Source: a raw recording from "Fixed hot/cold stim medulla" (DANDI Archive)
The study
The authors image live larval zebrafish by two-photon microscopy while the water flowing past them is warmed and cooled, to ask how neurons of the medulla (hindbrain) represent hot and cold.

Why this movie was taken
It is one of many optical planes, recorded one after another, each during its own run of the same temperature sequence. This is plane index 14 of fish 90 (5 days post fertilisation, nac -/-; Elavl3-H2B:GCaMP6s). The field can include neighbouring regions. The indicator is in neuronal nuclei: each small spot is a nucleus, brighter when its neuron is active. One grey panel, 171 frames, 0-1068 s; each frame averages 15 raw frames (6.3 s), so faster changes are blurred. Pixels 0.893 µm, field about 400 µm; light smoothing, fixed contrast, gamma 0.75, no motion or bleaching correction; focus may drift, and the picture may be rotated or mirrored. Approximate water temperature: 25 °C at start; cooling to 19 (29-77 s); stepwise warming to 34 (77-215 s); about 32.5 until 320 s; cooling to 18.5 (320-414 s), held to 497 s; 25 from 541 s; 32 from 660 to 731 s; cooling to 25.7 by 808 s and 18.5 by 923 s; warming to 29 (970-1007 s); 25 at 1051 s; 30 at the end.

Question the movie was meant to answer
Does nuclear fluorescence in this plane change with water temperature, and if so in which cells and when?

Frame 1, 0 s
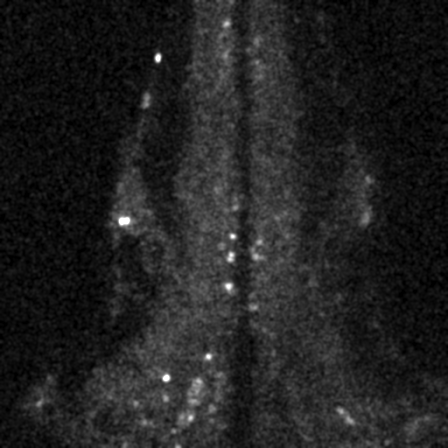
The hindbrain of a 5-day-old zebrafish larva is seen here at rest in 25 °C water, before any thermal challenge. Two columns of neurons flank a dark, nucleus-poor midline. They narrow toward one end, probably the tail, and broaden toward the other. Smaller cell groups lie outside the brain on both sides and may be cranial sensory ganglia, though position alone cannot settle that.

In work on larval zebrafish, trigeminal and other somatosensory neurons detect warming and cooling, partly through TRP channels, and pass the signal to hindbrain circuits. Those circuits turn temperature level and rate of change into altered swimming. Here, spikes admit calcium that reaches the nucleus and brightens H2B-GCaMP6s, a slow indicator that reports activity summed over seconds. The experiment asks which neurons follow cold, heat or temperature change.

Most neurons give only dim, even fluorescence, consistent with low activity. A few nuclei stand out: several pairs beside the midline, some scattered in the broad region and two intense spots in one lateral strip. They could be tonically active neurons, possibly some already tuned to 25 °C, or cells with high indicator expression, or non-neuronal autofluorescent bodies. One frame cannot separate these; the coming cooling to 19 °C begins to test it.

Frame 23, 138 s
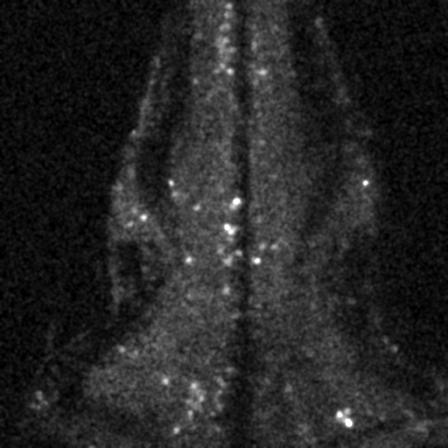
The hindbrain has been through its first cooling, to 19 °C at 77 s, and has been back at a steady 25 °C since about 102 s. Two groups of neurons changed at different points of that cycle. In one broad region, at least two nuclei that were dim in the opening 25 °C water light up as it nears its coldest, from 63-69 s, and fade by about 106 s after rewarming. Cold-driven firing fits, but one passage cannot prove it.

A second group brightens only after rewarming. From 113 to 138 s, midline nuclei on one side, two cells in the nearby lateral strip and more nuclei in the narrow region appear, although the water no longer changes. They could be responding late to the warming or rebounding from cold.

The tissue also moves. It creeps about 2 µm along the body axis at the coldest, and the lateral strips and their gap reshape, already by 25 s. Both groups could therefore have been partly unveiled by depth. Several midline nuclei stay bright through cooling, so cold does not gate them; tonic activity or high indicator expression would fit. The two intense lateral spots fade before cooling and return in the cold at 69-94 s, so they follow no simple thermal rule.

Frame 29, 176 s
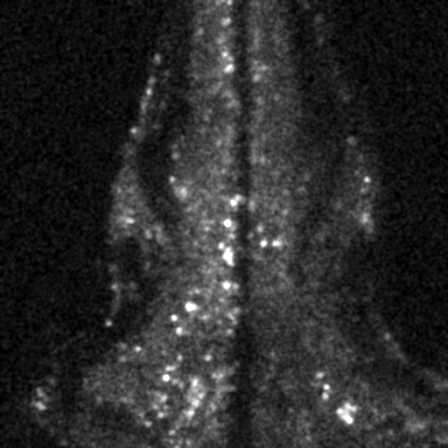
The water has passed a 30.6 °C peak at 160 s and is now cooling slightly, yet many hindbrain neurons on one side brighten together, the best candidate so far for heat-related recruitment. Because the rise outlasts the warming, it fits warmth itself, or nuclear calcium lagging behind the ramp, better than ongoing temperature change. It is staggered: a lone nucleus in the broad region lights up at 151 s and is dim again by 157 s, a cluster follows at 163 s, and by 176 s dozens shine across that side, roughly twice as many as at 157 s. The row beside the midline also strengthens roughly in place, as calcium building up in nuclei during sustained firing would do.

The change is selective: one nucleus across the midline and one farther lateral fade while their neighbours brighten, so a uniform gain in brightness cannot explain it. The opposite side adds only a small lateral group and a brighter pair near the midline.

This asymmetry could reflect one-sided premotor activity, perhaps for turning, or a tilted plane, since that side showed more bright nuclei from the start. The lateral strips still change shape modestly, so drift may contribute, and movement-related activity remains possible.

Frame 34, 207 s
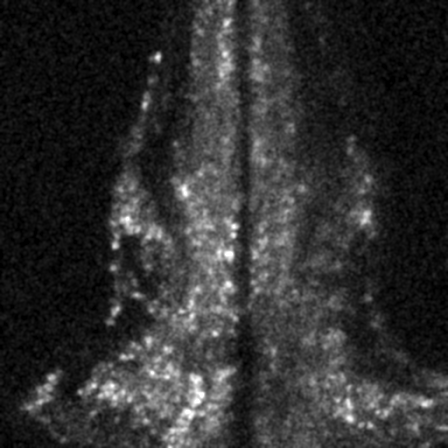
One small neuron group in the hindbrain dims at the end of a slight cooling from 30.6 to 28.8 °C, just before warming toward 34 °C resumes at 194 s. This oblique trio stays bright through 188 s, dims by 195 s and is weaker still at 201 s, although the water is already warming again. Nearby nuclei, including one in the broad region and several beside the midline, still match the 182 s view at 201 s, so focus is a poor explanation. Calcium is probably being cleared as firing falls with temperature, adapts, or ends with a movement; the midline neurons look more sustained.

The wider brightening at 207 s, as the water climbs through 32 °C, is much larger. Both broad regions and the lateral strips fill with new nuclei within one 6 s average. Heat-driven firing could contribute, but the tissue around the lateral gap also changes, so the brain has probably shifted, perhaps with a heat-evoked movement. The pair across the midline disappears at 182 s and returns at 188 s; a brief plane jump or a pause in firing could each do that, so it does not settle how far displacement shaped the earlier one-sided recruitment.

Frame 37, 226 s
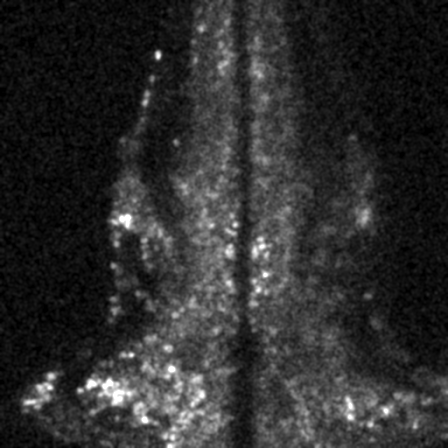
Just after the water peaks near 34 °C and settles toward 32.5 °C, the side that was already more active carries the steadier response. In its broad region a lateral cluster of neurons, unlit at 201 s, brightens at 207 s and by 226 s is about three times as bright as before. A lateral-strip pair brightens by 214 s and stays bright, while a nucleus at the column's lateral edge fades over successive frames. Sustained heat-driven firing fits, and movement-related activity could add to it. The cluster appeared together with the shift at 207 s, so depth may have helped reveal it.

On the quieter side, a compact group beside the midline appears active at 226 s. About ten nuclei there are indistinct at 207-220 s and bright at 226 s, while their counterparts across the midline stay visible, slightly dimmer. A synchronous burst could raise nuclear calcium within one 6 s average, perhaps in premotor neurons driving a swim or turn, or in cells responding as warming ends. The lateral strip and broad region on that same side lose nuclei at the same moment, so a local plane shift may also have revealed cells that were already bright. Persistence would favour sustained firing.

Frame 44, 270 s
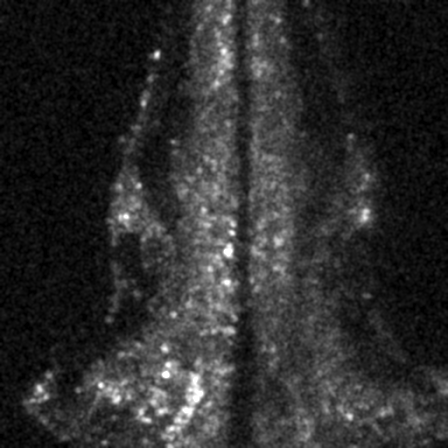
During the hold near 32.5 °C, neurons on the more active side appear to separate into fading and sustained groups. The lateral cluster of the broad region, the cells beyond its edge and the lateral-strip pair dim over successive frames and stay weaker at 270 s. The row beside the midline on that side remains bright, so bleaching or uniform dimming is a poor explanation. Adaptation to steady heat, or calcium clearing after the warming ramp, would fit the fading cells; tonic firing or high indicator expression would fit the row. A slow tilt of the plane could still mimic this split.

The two sides also seem to trade activity. The compact group across the midline breaks up by 232 s. At 245 s that side's midline cells and a mirror-image oblique band are the stronger, while the oblique band and midline row on the first side are weak; at 251 s and again at 270 s the first side leads, its band intense and a short row reaching the midline. The lateral strips keep nearly the same form throughout, so alternating left and right firing now explains these swings better than depth, although small local shifts remain possible.

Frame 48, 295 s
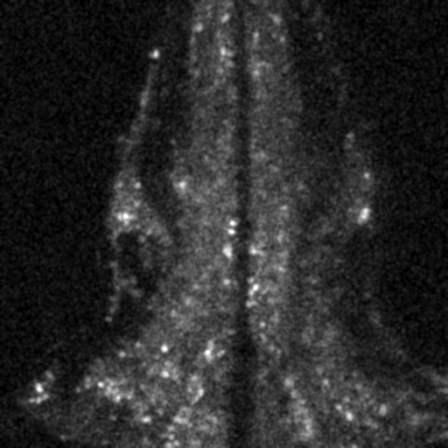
The left and right hindbrain take turns being active while the larva sits in steady heat. A group of neurons beside the midline and that side's oblique band are strong at 276 s, largely lost by 289 s and back at 295 s, together with a nucleus in the broad region on the other side. The largest nucleus in the opposite midline row does the reverse: almost gone at 283 s, it returns brightly at 289 s with its own oblique band, and both are weaker at 295 s.

Displacement is a weaker explanation than it first seems, because the lateral strips and their gap hardly change from 289 to 295 s while the two midlines swap. Left-right alternation is known from turning circuits of the larval anterior hindbrain, and there it speeds up in warmer water [PMC10171858]. Whether these are the same neurons is not known, and 6 s averages are too coarse to measure the rhythm or to show that it drives turns.

The midline row is therefore better read as rhythmically than as tonically active. When similar views are compared, the oblique band is dimmer at 289 s than at 270 s while the large midline nucleus is about as bright, so local adaptation to the heat is possible.

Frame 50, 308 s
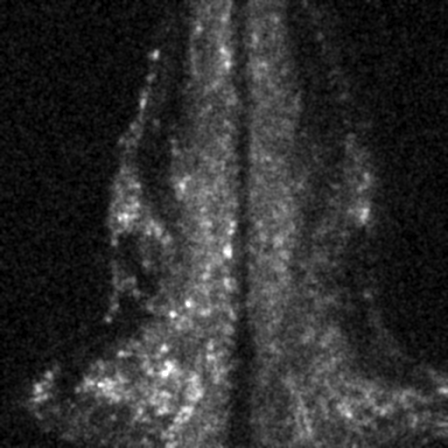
Water is still held near 32.5 °C, so no temperature step explains the regrouping of bright neurons across the hindbrain. On the more active side, two neurons between the midline row and the lateral edge appear at 302 s and remain bright at 308 s. The lateral strip on that side still resembles its 295 s view when they first appear, so a burst of firing, perhaps linked to movement, is possible, though local tissue displacement could also have revealed them.

The wider change at 308 s is weaker evidence. The broad region fills with nuclei while the lateral strip also gains nuclei along its inner arm, so a different depth has probably come into view. Across the midline, the returning group shrinks to one clear nucleus at 302 s and is lost by 308 s, as in its earlier swings; waning activity on that side fits the first step, while the depth change may share in the second. The large midline nucleus persists through both views. Cooling from 320 s will test whether any of these cells depend on heat.

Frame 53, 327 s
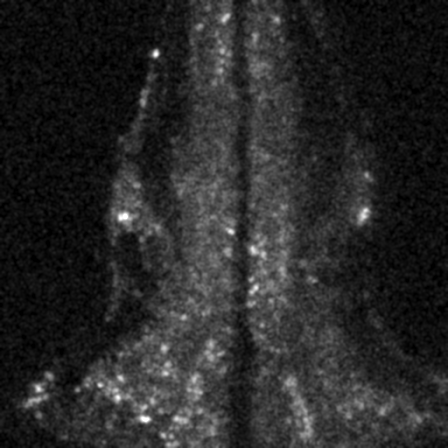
Cooling has only just begun, and the hindbrain shows no clear response to it; activity instead keeps swinging between the two sides as it did in steady heat. The large midline nucleus, its row and its oblique band are bright at 320 s and weaker at 327 s, when the group across the midline and that side's oblique band return strongly. The lateral strips look much the same in both frames, so alternating firing of left and right circuits fits better than a change of depth. The earlier loss of the large nucleus, at 314 s, is less clear: the broad region and strip change at the same time, so displacement probably contributed. The two neurons that might have burst at 302-308 s also disappear then, with only one returning weakly, which now favours displacement for them.

The lateral strip on the more active side behaves differently. A compact spot, probably one or two neurons, brightens at 314 s and stays intense while the midlines swap. This better fits sustained firing, although the strip may move separately from the brain. Because it began in steady warm water, cooling did not start it; dimming as the water cools would support heat dependence.

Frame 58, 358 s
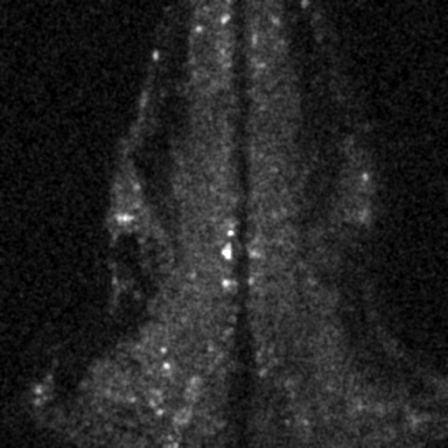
Cooling, to probably about 27 °C so far, coincides with many hindbrain neurons falling quiet while a few near the midline stay bright. The large midline nucleus and its companions return by 333 s, probably as activity swings back to that side, and then hold steady. Against that stable reference, the broad region on their side dims progressively from 333 s, its oblique band fades from a peak at 339 s, and the group across the midline weakens to a few nuclei. The left-right swings die away as well. This slower decline suits nuclear calcium clearing as firing stops, so heat-driven neurons may be losing their drive. The band brightened after cooling began, however, so a transient movement- or cooling-related burst is also possible, and slow tilt is not excluded.

In the lateral strip across the midline, a bright spot persists until 352 s and is weak at 358 s, while its neighbour remains. The intense spot in the opposite strip stays bright, so cooling has not yet supported heat dependence there.

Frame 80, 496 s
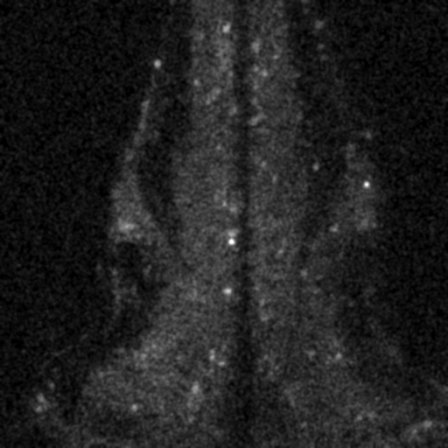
Deepening cold quietens most of the hindbrain, leaving fewer than twenty clearly bright nuclei by 496 s, and separates its neurons more convincingly than the heat did, because depth now drifts slowly. The large midline nucleus shrinks as the water cools but stays bright until about 415 s, then vanishes by 440 s, some 25 s into the hold near 18.5 °C. Two neighbours in its row persist, so general dimming is not the cause. Its firing may lapse in sustained cold, although all tissue creeps about 5 µm along the body axis, so drift could also remove one cell.

In the broad region on the same side, one neuron does the opposite: dim at 358 s, it brightens through cooling, is strongest near 402-415 s, stays bright to 452 s and is faint by 496 s. A neighbour peaks near 396-408 s and fades by 420 s. Both were also bright at 75-88 s, near the first cold minimum. This repeat makes them the best candidates yet for a cooling response that adapts in sustained cold.

The intense spot in the nearby lateral strip fades at 377-396 s but partly returns in the cold by 415 s, and it was bright in the first cold too, so heat dependence is unlikely. A nucleus in the opposite strip brightens from 452 s.

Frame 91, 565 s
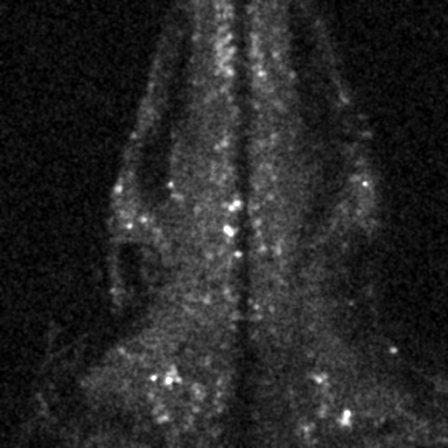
Rewarming from 18.5 °C to 25 °C is followed by bilateral brightening across the hindbrain, and its cells largely repeat those that lit at 113-138 s after the first cold. The neurons stay quiet through 528 s, early in the ramp. Cells beside the midline in the narrow region then appear by 540 s and strengthen roughly in place at 553 and 565 s, a build-up expected as calcium accumulates in nuclei. In one lateral strip, four cells light up at 540-547 s, peak at 559 s and have mostly faded by 572 s; two of them did the same in the first rewarming. A brief response to warming, or rebound from cold, would fit. Clusters in the broad regions light up by 559-565 s, after the ramp has ended. Sustained firing or movement could drive them, and the dimmer opening view at the same 25 °C suggests that thermal history matters.

The lateral strips change shape between 528 and 540 s, so some cells were probably unveiled by displacement, and the whole view may be the depth that follows each rewarming. The large midline nucleus is still missing; the bright pair nearby sits where the 113-138 s pair was. The opposite strip's nucleus stays bright throughout, so continued cold is not needed to maintain it. The candidate cold-responsive neuron shows no identifiable return.

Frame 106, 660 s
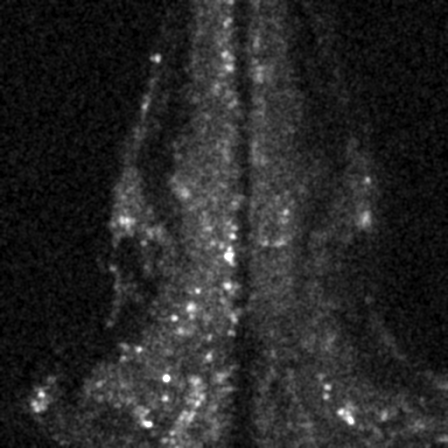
Neurons in one broad region of the hindbrain brighten again as the water warms from 25 to 32 °C, giving the one-sided recruitment at 176 s a possible repeat. A diagonal scatter of cells and an oblique band are weak or absent at 628 s, appear by 641 s, and by 660 s more scattered nuclei have joined. A chain of midline nuclei on the same side holds its arrangement throughout, so a whole-plane jump fits less well; heat- or warming-driven firing, or linked premotor activity, could explain it.

Two points weaken this. At least one diagonal nucleus also brightened in place at 578 s in 25 °C water and had faded by 597 s, so it does not need heat. The opposite broad region stays quiet while midline cells in the narrow region fade, as a tilting plane might produce.

Only part of the 565 s brightening lasted: one broad-region cluster broke up by 616 s at 25 °C, while its counterpart across the midline remained bright. A lateral-strip spot on that counterpart's side appeared by 616 s and persisted.

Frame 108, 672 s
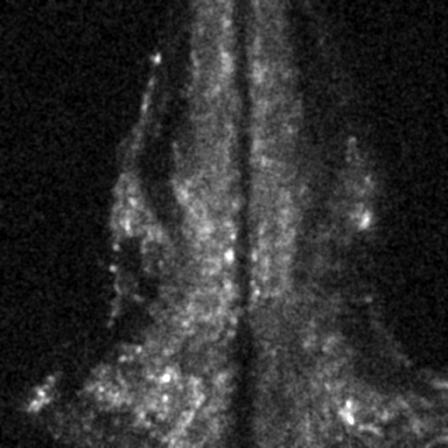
The larva probably moved during this 32 °C hold. At 672 s many separate neurons merge into a diffuse haze on both sides, and a lateral cluster beside the broad region stretches into a streak. Averaging over several tissue positions or depths would do this. In other work heat promotes swimming in larval zebrafish, so a heat-evoked swim attempt is plausible, but no tail is seen here. The broader glow is therefore not evidence of mass recruitment.

The disturbance may have begun by 666 s. The diagonal scatter is already fading and one neuron near the midline has gone, while several midline neurons and a small group across from them brighten. Brief firing could add calcium to those midline nuclei, but losing neighbours this abruptly points to displacement rather than adaptation to heat.

The large midline nucleus and the brightest neuron in the broad region keep their places throughout, fitting sustained activity or high indicator expression. The possible heat response at 660 s remains untested until a sharp matching view returns.

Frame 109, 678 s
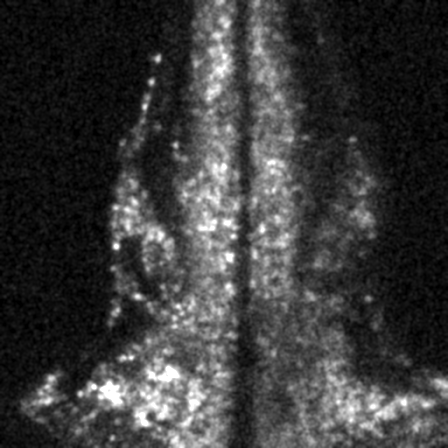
Many hindbrain neurons on both sides now look strongly active, within about 6 s of the probable movement and while the water is still near 32 °C. The haze resolves into separate nuclei, so the tissue has largely stopped moving. Dense bright clusters fill one broad region, the midline column on that side brightens along much of its length, and the opposite side brightens less. Firing during a heat-evoked swim attempt could have loaded these nuclei with calcium, and sensory feedback or arousal could add to it. I was therefore too firm at 672 s: the glow may have hidden real recruitment.

Depth has probably changed too. The nearby lateral strip gains a ring of cells beside its gap, while the intense nuclei in the opposite broad region and strip lose prominence. The large midline nucleus stays in place, so the displacement there is probably small. Gradual dimming in a stable view would support calcium clearance; abrupt loss would favour displacement.

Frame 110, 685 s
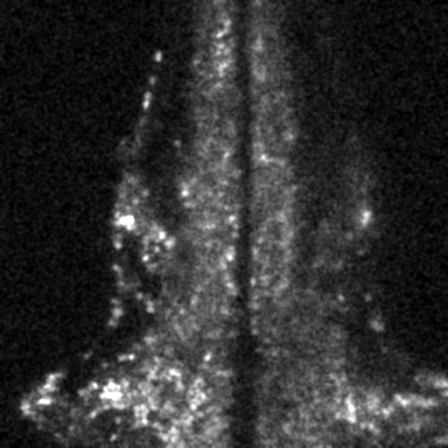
The widespread activity suggested at 678 s does not last, and much of that brightening probably came from a different tissue depth. Neurons in both midline columns lose their bright clusters within about 6 s, while the large midline nucleus keeps its place. Calcium clearance after a burst could contribute, but new structures appear at the same moment: a bright cell at the column's lateral edge and, across the midline, a spot with a thin transverse extension. A nuclear indicator should not fill a process, so that could be an unusual cell, a non-neuronal structure or distortion from movement.

One broad-region cluster stays bright, so neurons there may still be firing in the 32 °C water. In the nearby lateral strip, probably two adjoining cells become intense, while the chain and the ring beside the gap remain recognisable. These cells are candidates for heat- or movement-related firing, but slight displacement could reveal them; persistence would strengthen the case.

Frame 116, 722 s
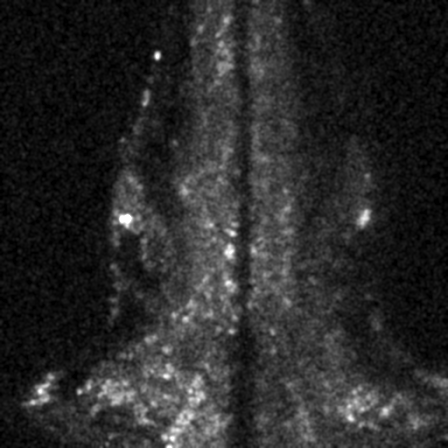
Neurons in the most active broad region of the hindbrain are quietening while the water is still held near 32 °C. Their bright cluster stays strong to 697 s, then dims in place over successive frames. A steady decline over about 25 s suits calcium clearing from nuclei after movement-related firing, or adaptation to steady heat, better than the abrupt losses at 685 s did.

Slow drift, perhaps as tissue settles after the movement, is an alternative. The ring beside the lateral gap and the cells along the strip fade over the same period, while the oblique band becomes clearer from 704 s, somewhat as at 660 s.

The intense pair in that strip persists as its neighbours fade, strengthening the case for sustained firing, though high indicator expression could also explain it. The large midline nucleus also remains. The transverse extension has gone by 691 s, so movement distortion or a brief depth change is likelier than a lasting response. Cooling from 731 s will test whether the persistent cells need heat.

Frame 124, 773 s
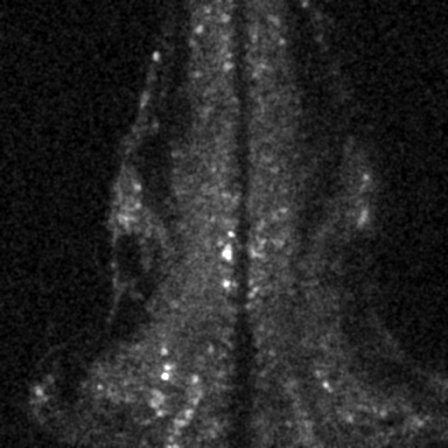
Heat-associated activity in the hindbrain subsides as the water cools from 32 °C to probably about 29 °C, much as it did in the first cooling at 358 s. The diagonal scatter of neurons and the wider cluster in the more active broad region thin out between 729 and 754 s. Three nuclei among them stay bright, so uniform dimming is unlikely. Waning thermal or movement-related drive would fit, but the lateral gap reshapes meanwhile, so slow drift may share in the loss. The two sides briefly trade activity again: at 735 s the midline group and oblique band across the midline brighten while the band on the more active side weakens, and at 741 s that side leads, with little change in the strips, as in the swings of the first heat.

The intense strip pair already dims by 729 s, just before cooling, and is weak by 741 s. Cooling did not start that decline, and the sustained firing I favoured at 722 s now looks less secure.

The large midline nucleus fades at 754 s and is bright again by 766 s, through a brief depth shift or a pause in firing. Its strength at 773 s shows that this much cooling does not silence it; the approach to 18.5 °C will retest its earlier loss in deep cold.

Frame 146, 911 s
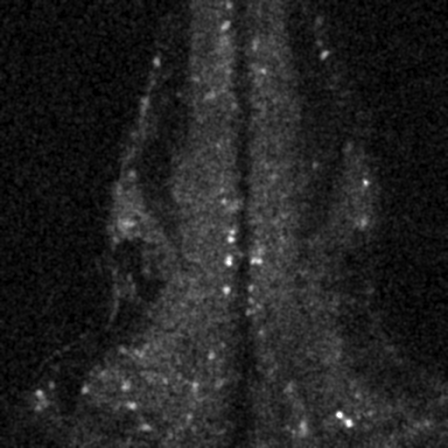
Most of the hindbrain's second quietening is over before deep cooling begins: bright neurons are fewest near 829 s, when the water has only fallen to about 25 °C, well below the activity at 25 °C after rewarming. In the more active broad region, a bright pair of neurons holds through 798 s, weakens by 817 s and is gone by 867 s, and the oblique band fades with it. This gradual loss fits falling warmth- or movement-related drive and calcium clearance. The large midline nucleus shrinks by 810-817 s but stays bright through 911 s, near 20 °C, so falling temperature alone has not silenced it.

The earlier cold candidate in that region returns. It emerges by 817 s, peaks at 823-835 s, fades by 867 s and recovers modestly by 911 s, when the neighbour that accompanied it in both earlier coolings also brightens. The repeat supports a cooling response, though the first peak came near 25 °C. Across the midline, two adjoining neurons appear by 842 s, strengthen by 867 s and stay bright. The same pair was bright for long stretches at 25-30 °C, so it is not cold-selective.

All the tissue creeps about 3 µm along the body axis between 773 and 911 s, so changing depth may contribute.

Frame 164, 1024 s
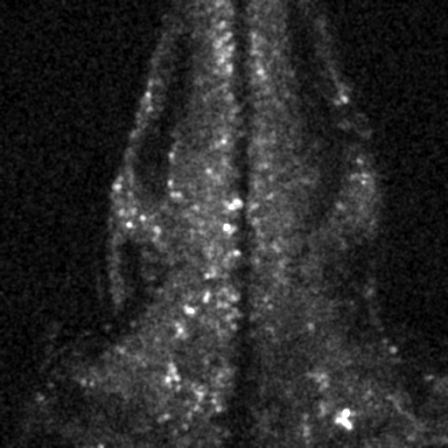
Cold and rewarming again engage different hindbrain neurons. In one broad region, several nuclei brighten from 905 s and peak near 930 s, as the water reaches 18.5 °C; most have faded by 955 s although it stays cold, while one persists more weakly. At least two of them were bright near the coldest point of both earlier coolings. A third repeat favours an adapting response to cooling. The large midline nucleus does the opposite, bright at 930 s and lost by 955 s, repeating its disappearance about half a minute into the first long cold hold.

Neurons are still quiet at 986 s. By 1005 s, during rewarming to about 29 °C, four spots light up in the lateral strip of the more active side, the same set as at 547-559 s, and a band of broad-region neurons brightens toward the midline, while the strip outline and several midline nuclei hold their places. These are strong candidates for warming-driven firing or rebound from cold. The far wider, bilateral brightening at 1024 s, just past the peak, is less secure: both strips reshape, so a new depth probably contributes, perhaps after a swim.

Across the midline, one cell of the pair dims before rewarming and the other stays bright past 998 s, then an intense cluster appears at their site, further evidence that the pair is not cold-selective.

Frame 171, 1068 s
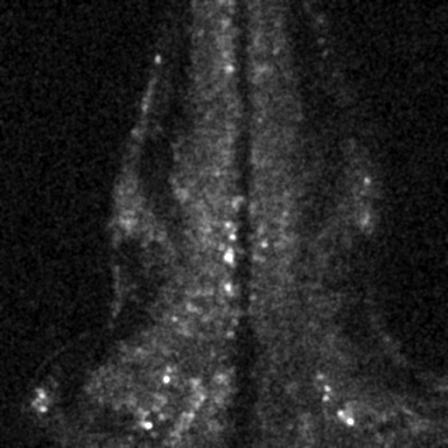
Neurons in the more active broad region keep brightening after the 29 °C peak, while the water cools toward 25 °C, so temperature level alone does not explain their activity. A diagonal chain strengthens in place from 1024 to 1030 s and stays bright through 1043 s, beside midline nuclei that hold their arrangement. Cells along the same diagonal also brightened at 163-188 s, at 572-597 s after rewarming from cold, and at 634-660 s. Lagging nuclear calcium, rebound from cold, a response to cooling or movement-related firing could each fit. A row in the nearby lateral strip appears at 1030 s but is mostly lost by 1037 s, through a short burst or local displacement.

By 1055 s the chain has gone, the lateral gap has reshaped and a cell group outside the brain has appeared, which favours a new depth. Midline neurons brighten from 1062 to 1068 s during the last warming, and the large midline nucleus reappears, but this is too short to establish tuning. The intense cluster across the midline shrinks only at the end.

Overall, a quiet long cold, a few neurons that brighten near the end of each cooling and a burst of activity after each rewarming all recur, but shifting depth still limits how firmly any one neuron can be called tuned.

